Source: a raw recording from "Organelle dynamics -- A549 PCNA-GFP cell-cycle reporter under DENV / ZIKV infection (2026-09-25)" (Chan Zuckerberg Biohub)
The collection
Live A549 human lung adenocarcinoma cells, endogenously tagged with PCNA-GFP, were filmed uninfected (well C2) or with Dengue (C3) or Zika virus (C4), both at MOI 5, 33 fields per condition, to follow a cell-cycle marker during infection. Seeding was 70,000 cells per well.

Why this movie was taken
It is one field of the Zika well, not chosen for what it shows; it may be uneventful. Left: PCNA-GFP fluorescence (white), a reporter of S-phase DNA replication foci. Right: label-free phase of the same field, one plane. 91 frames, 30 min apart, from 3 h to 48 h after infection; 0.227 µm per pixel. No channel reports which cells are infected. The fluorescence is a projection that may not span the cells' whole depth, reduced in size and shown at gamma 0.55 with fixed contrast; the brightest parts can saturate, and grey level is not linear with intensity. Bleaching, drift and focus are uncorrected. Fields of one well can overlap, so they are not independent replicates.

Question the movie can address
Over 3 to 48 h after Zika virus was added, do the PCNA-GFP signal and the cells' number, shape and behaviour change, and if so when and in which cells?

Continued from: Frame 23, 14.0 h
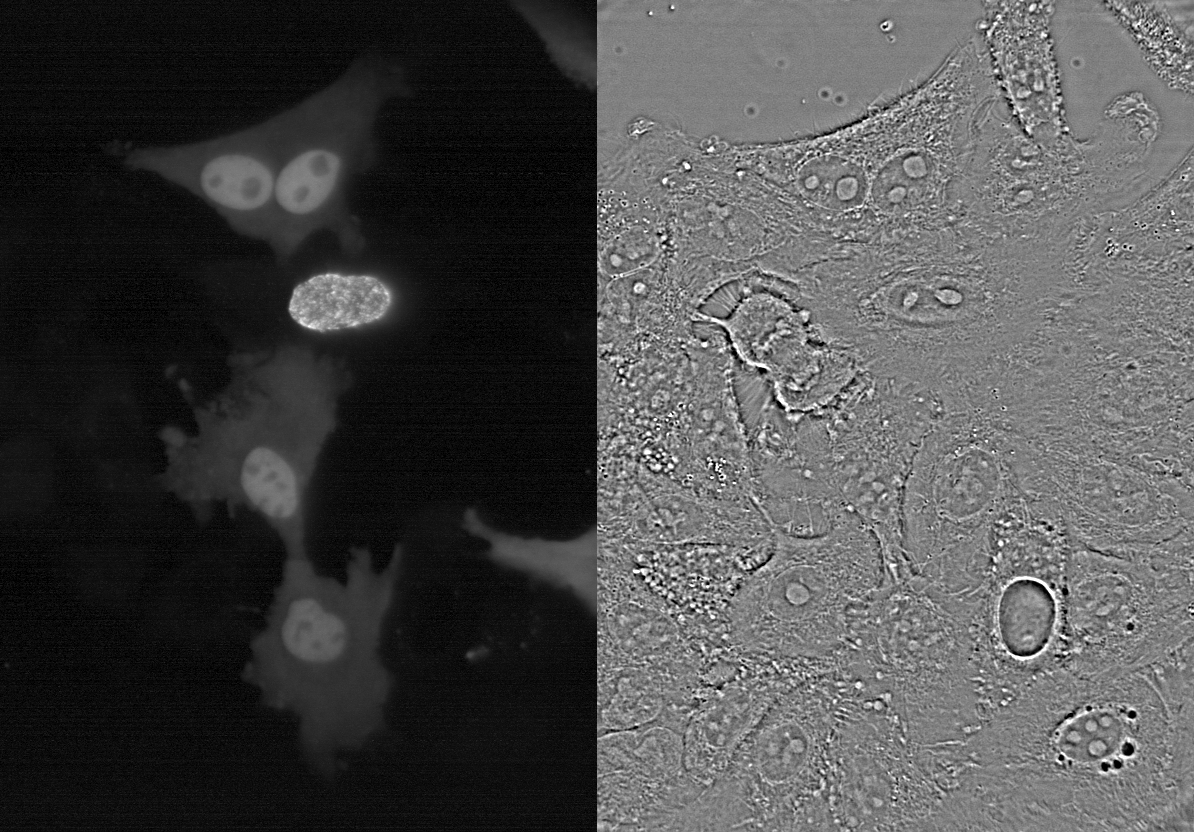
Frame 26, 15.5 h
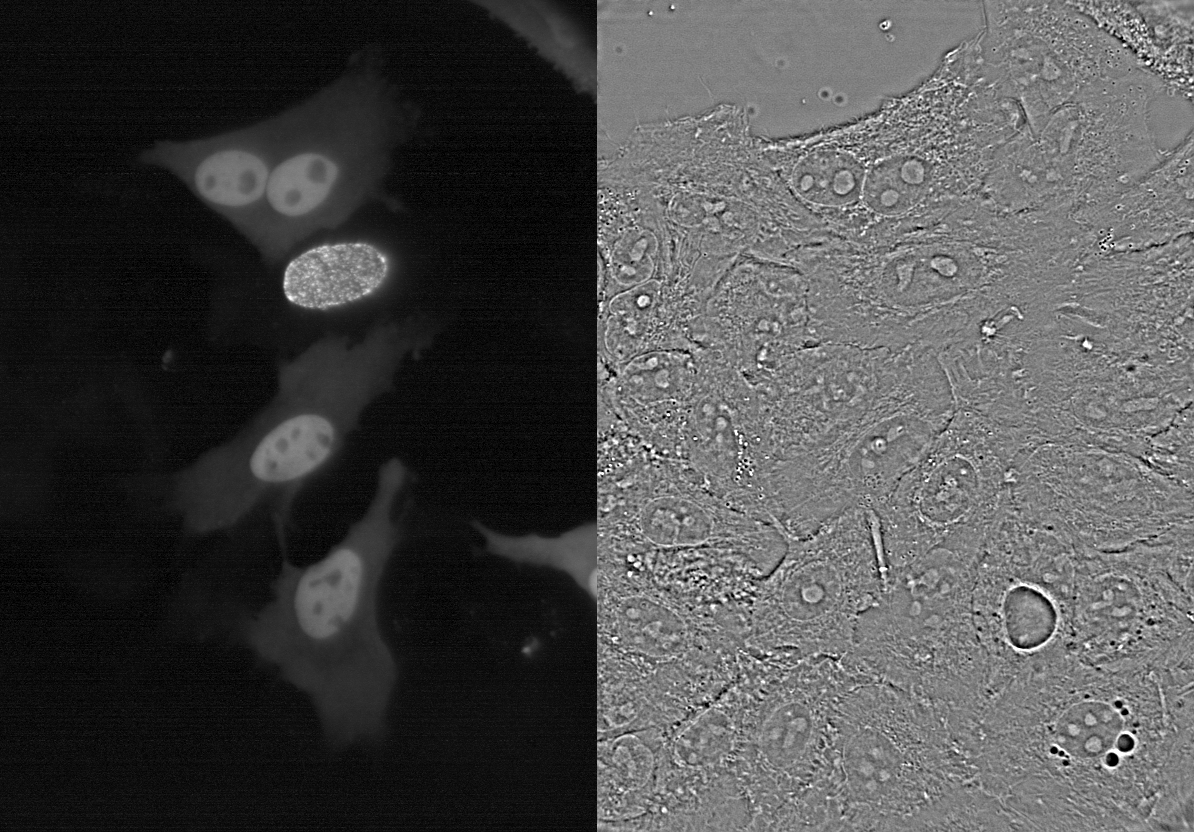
The daughters of the lowest cell are rebuilding G1 nuclei as they move apart. Between 14 and 15.5 h both nuclei swell into smoother ovals and their PCNA brightens without forming foci, consistent with continued import and chromatin decondensation. Each cell stretches its own protrusions while the bridge thins to a thread. The thread still seems to link them at 15.5 h, so abscission is probably incomplete, which is not unusual 2 h after division.

The bilobed contracted cell was most likely dividing: it flattens within 30 min, and two nuclei then lie in its place, making simple retraction less likely. At the border, the elongated daughter also spreads, closing most of the adjoining gap in the sheet.

The middle cell keeps dense foci with a more continuous bright rim, suggesting mid-S replication at the nuclear periphery, 11.5 h after onset. The binucleate cell's PCNA stays smooth. Large perinuclear droplets persist in one lower cell, but division and spreading continue, with no Zika-specific change evident.

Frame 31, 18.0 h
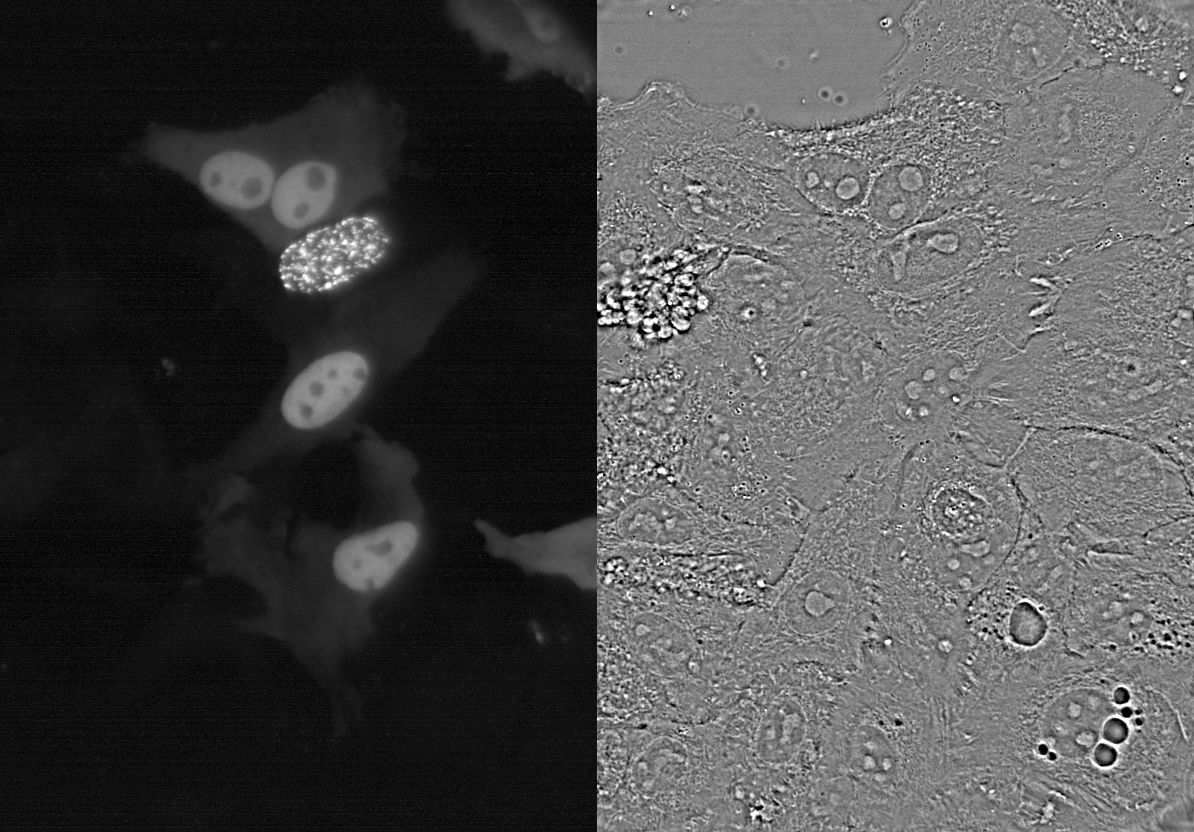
The middle cell is passing from mid into late S phase. Its dense PCNA speckle coarsens steadily from about 16.5 h, and by 18 h it has resolved into large, bright foci inside the nucleus and at its rim. Clamps are probably concentrating at clustered, later-replicating heterochromatin, as in the lowest cell earlier. S phase has now lasted 14 h, but this is not evidence of stress: uninfected cells filmed in the same experiment also take about 15 h and coarsen in the same order.

The daughters' thread is lost from view by about 17 h, suggesting abscission. The lower nucleus notches and then re-rounds as its cell changes shape; both keep smooth PCNA, consistent with G1.

At the sheet's side, a mass of tightly packed blebs appears between 17.5 and 18 h, without evident PCNA-GFP. An unlabelled cell is probably undergoing apoptosis; one possible death cannot be attributed to Zika. Beside the lower daughter, an unlabelled cell's nuclear region becomes rounder and more granular: prophase, organelle crowding or viral membrane remodelling could explain it. The large vacuole shrinks gradually.

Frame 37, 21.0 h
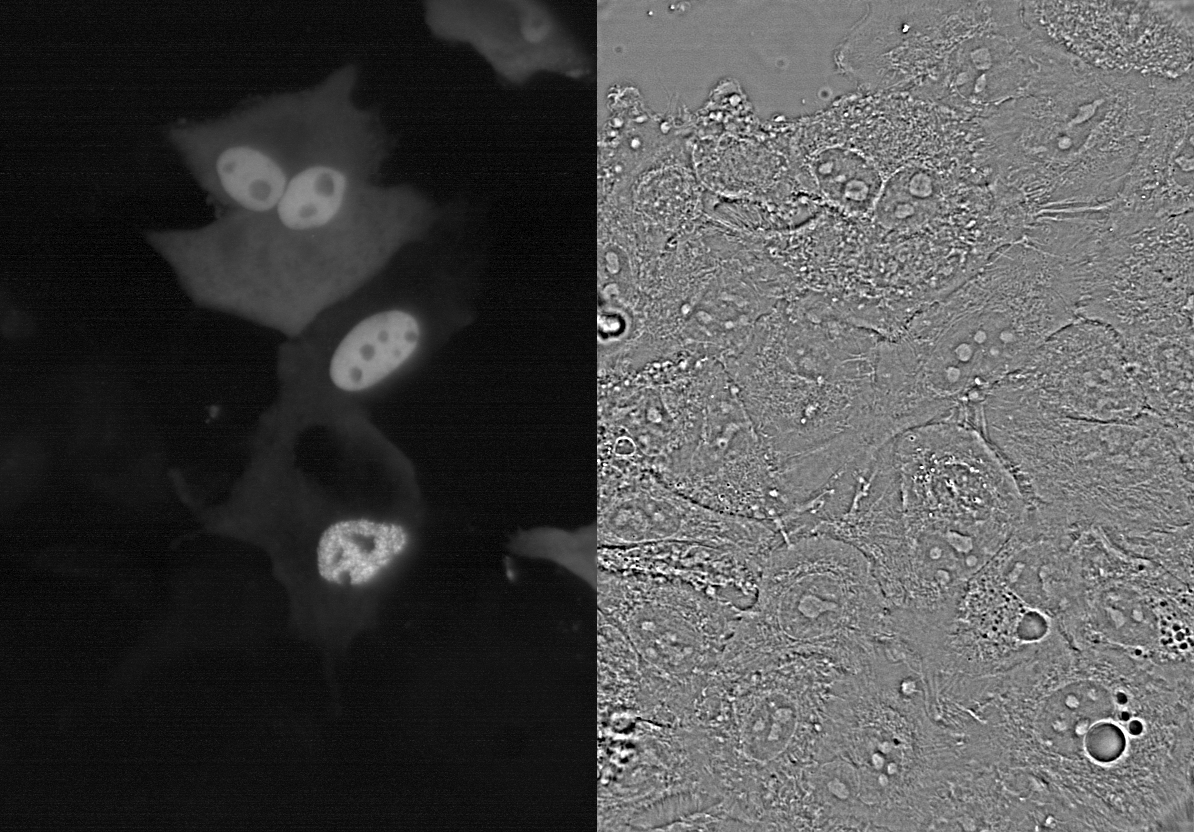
The middle cell completes S phase and probably enters mitosis. Its late-replication foci are still large at 18.5 h, but by 19 h only a few remain in refilled nucleoplasm, and PCNA is smooth from 19.5 h, consistent with G2. By 21 h PCNA spreads evenly through the still-flat cell and the bright nucleus is gone, as expected when the envelope breaks down; rounding has yet to confirm mitosis. S phase lasted about 15 h, similar to uninfected cells filmed in the same experiment, and G2 about 2 h, so replication shows neither slowing nor terminal arrest.

The lower daughter enters S phase: its smooth PCNA is faintly mottled at 18.5 h and gathered into clear fine foci at 19 h, about 5–5.5 h after division. Its sister stays smooth, so their G1 lengths diverge. The binucleate cell also stays smooth.

Unlabelled cells keep dividing. One at the sheet's side draws in on retraction fibres at 20 h with an evident metaphase plate and has flattened by 20.5 h. Beside the binucleate cell, another contracts at 20 h, becomes bilobed and respreads blebbing, probably after division. The blebbed mass shrinks to a small remnant, fitting death or exit from the field. The granular region persists, making prophase unlikely, while droplets in the lower cell appear to fuse into one large vacuole, not specifically viral.

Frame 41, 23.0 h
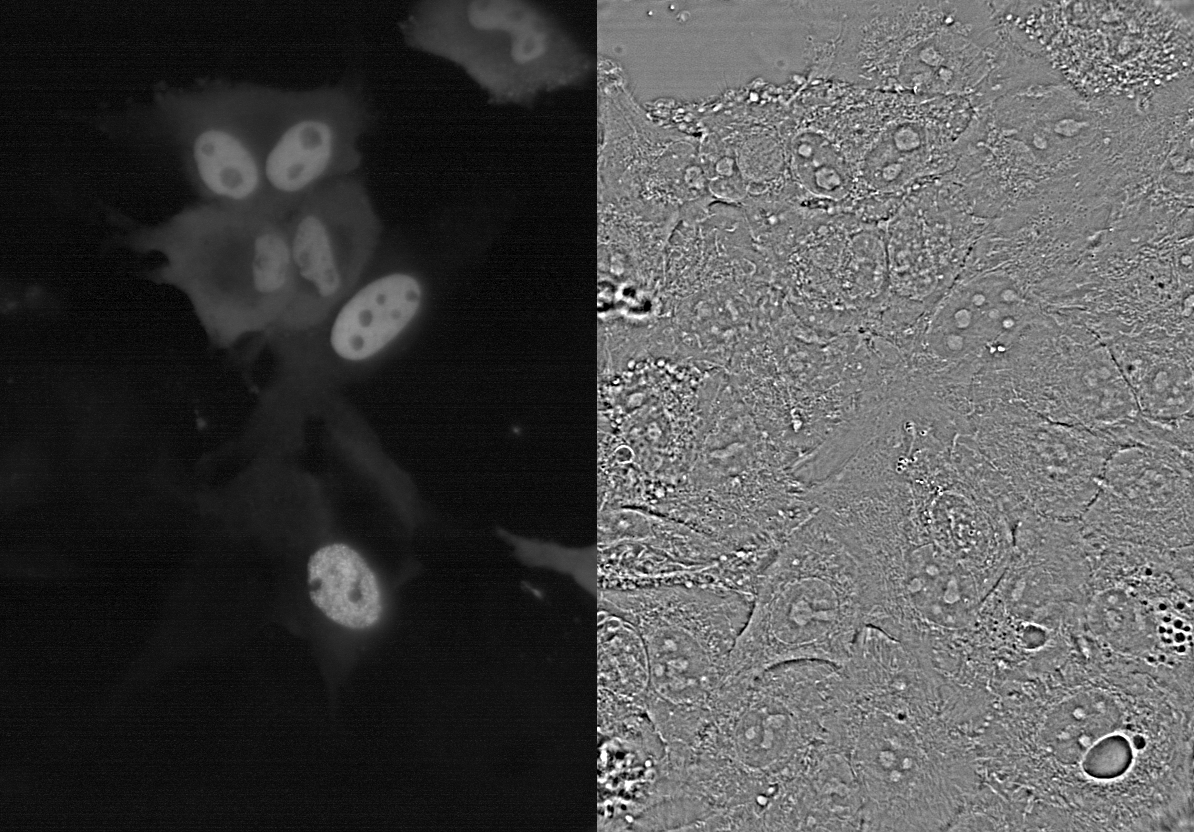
The middle cell divides, confirming that the loss of its bright nucleus at 21 h was mitotic entry. By 21.5 h it is round on retraction fibres, with a dark bar excluding PCNA, probably the metaphase plate. By 22 h it has split into two blebbing daughters, which respread by 22.5 h. PCNA then regains nuclear contrast as import resumes, although the elongated, irregular nuclei remain much dimmer than established ones at 23 h. A 15 h S phase therefore did not prevent timely division.

The lower daughter keeps dense foci, finer and more even by 23 h, consistent with early S phase 4 h after onset. Its sister stays smooth, so its G1 has now lasted at least 9 h. The binucleate cell's nuclei move apart and also stay smooth.

Near the sheet's side, an unlabelled cell contracts with a central band at 22 h and flattens within 30 min, probably dividing. A PCNA-positive cell entering the field has a curved, lobed nucleus and abundant cytoplasmic PCNA; recent mitosis, stress or infection could explain this.

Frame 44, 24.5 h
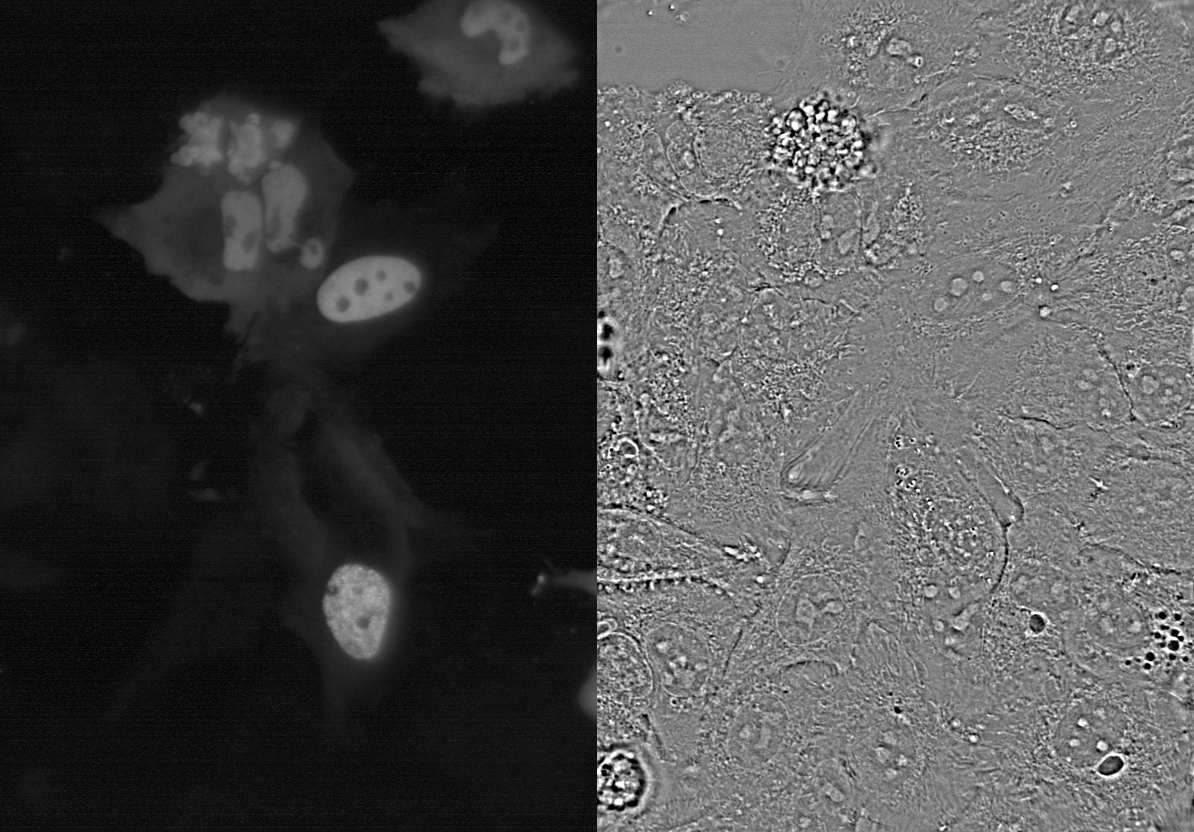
The binucleate cell dies, probably by apoptosis, and is the first PCNA-labelled cell to do so. At 23.5 h it was still spread with smooth oval nuclei. By 24 h it has contracted and blebbed all round as both nuclei shrink and indent, and by 24.5 h it is a ball of packed blebs with PCNA in irregular clumps. Caspase-driven actomyosin contraction and nuclear breakdown would explain this speed. The joint collapse supports one shared cytoplasm. The cell showed no S phase beforehand, but its early blebbing makes prior stress as plausible a cause as Zika. A second blebbed body, at the field's margin, rounds up and may also be dying.

One middle-cell daughter extrudes a small PCNA-containing body from its irregular nucleus; at 24.5 h a thin tail of nuclear PCNA still reaches towards it. This is probably a nuclear bud, perhaps from faulty chromosome segregation. Both daughters' nuclei brighten as import continues.

The lower daughter stays mottled, 5.5 h into S phase, and its sister remains smooth. The lower cell's large vacuole shrinks sharply, so it is reversible.

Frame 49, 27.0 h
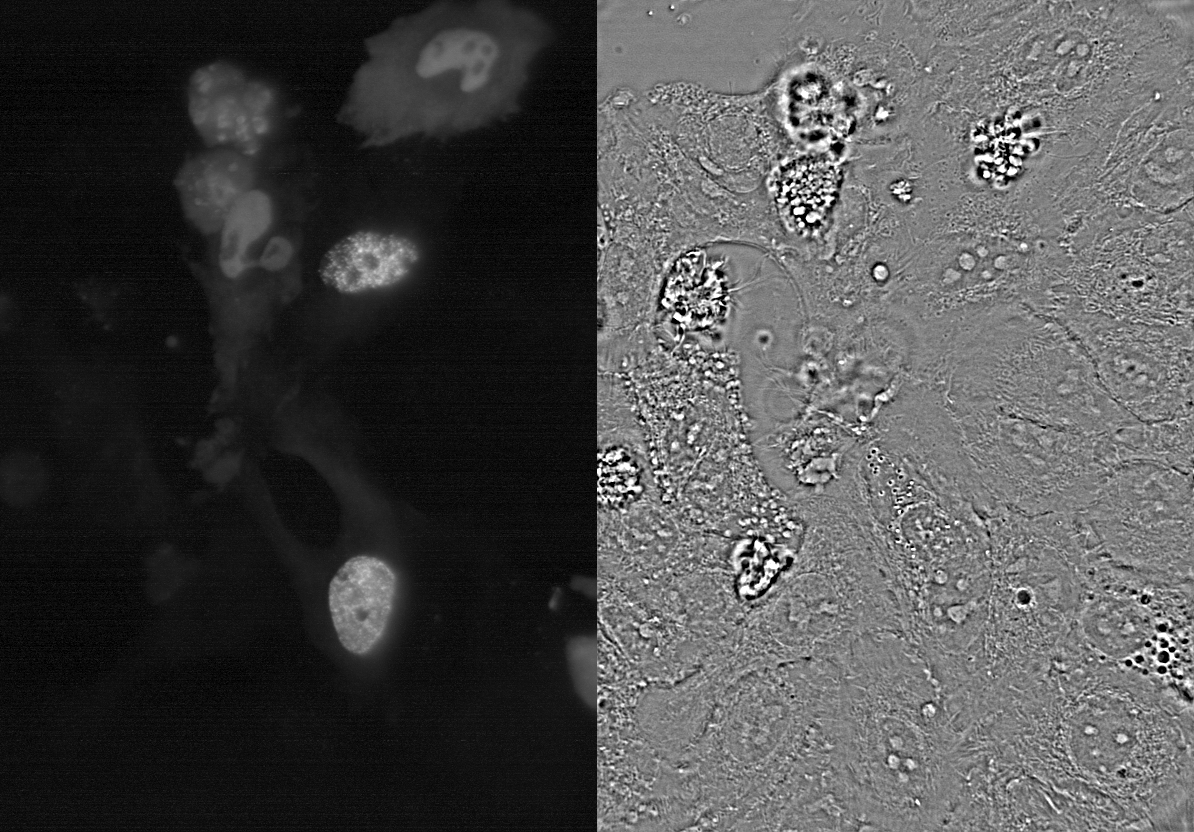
Cell death changes from isolated events to a cluster. At least four unlabelled cells contract into tightly blebbed bodies between 25 and 27 h, reopening a gap in the sheet, and the first, beginning at 25 h, has swollen into pale blisters by 26.5 h. That order fits apoptosis followed by secondary membrane failure. About a day after infection is plausible timing for Zika-induced death, but contact stress or culture conditions could contribute, and infection remains unmarked. Death does not stop division: close to one dying cell, another balls up on retraction fibres at 25.5–26 h and has flattened by 26.5 h, probably after mitosis.

One middle-cell daughter also dies: its cytoplasm retracts and its nucleus narrows at 26.5 h, and by 27 h it is a blebbed ball with PCNA dispersed and clumped. The surviving daughter's nuclear bud is still joined to its nucleus by a thin PCNA strand.

The lower daughter's sister stays smooth until 26 h, then forms sparse foci and, by 27 h, many bright ones. It has probably entered S phase after about 13 h of G1, although its smaller, irregular nucleus leaves replication stress possible. The lower daughter still replicates, 8 h after onset.

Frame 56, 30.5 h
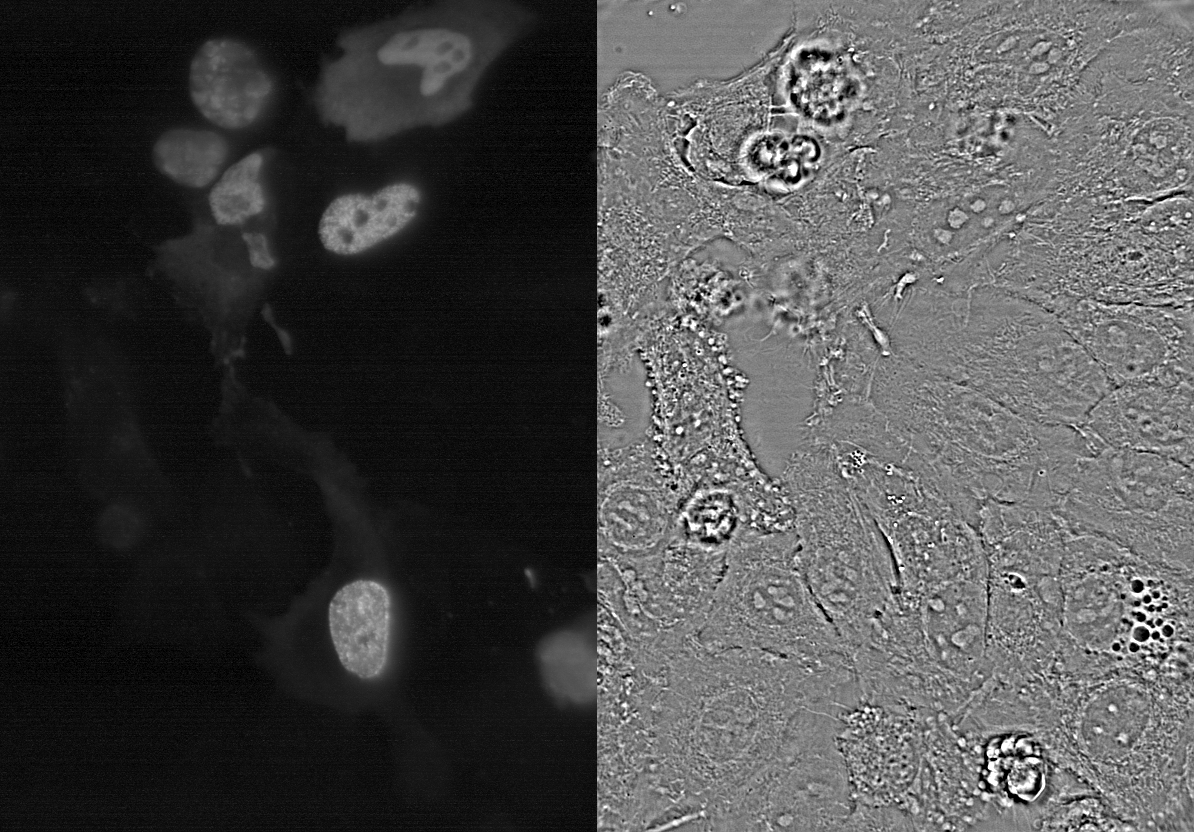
The lower daughter's sister has settled into S phase. Between 27 and 28 h its coarse PCNA foci become a dense, even speckle, and by 30.5 h its nucleus has grown from about 150 to 190 µm² and is smoother, with clear nucleoli. The middle cell did the same after S entry, so I now favour normal early replication over stress. The lower daughter stays finely mottled, 11.5 h into S phase, with a brighter rim and inner cluster that suggest mid-S.

The surviving middle-cell daughter deteriorates in shape but lives: its nucleus crumples, the small body looks detached, and a round PCNA-excluding region, perhaps a vacuole, appears alongside. The large cell with cytoplasmic PCNA bends its nucleus further. In A549 cells Zika replication membranes gather on one side of the nucleus (PMC13288479) and might press on it, but faulty division or stress could explain both, and lobed nuclei also occur in uninfected fields of this experiment.

Two unlabelled dead bodies fade to pale residues, probably by lysis, while the two PCNA-labelled ones round up and keep their PCNA. Division continues: one lower cell draws in at 28.5 h, is already two joined bodies at 29 h and leaves paired nuclei, while another is round on retraction fibres at 29 h and respreads, granular and blebbing, by 29.5 h. Beside it a body blebs from 29.5 h and stays rounded, perhaps a failing daughter or a dying neighbour.

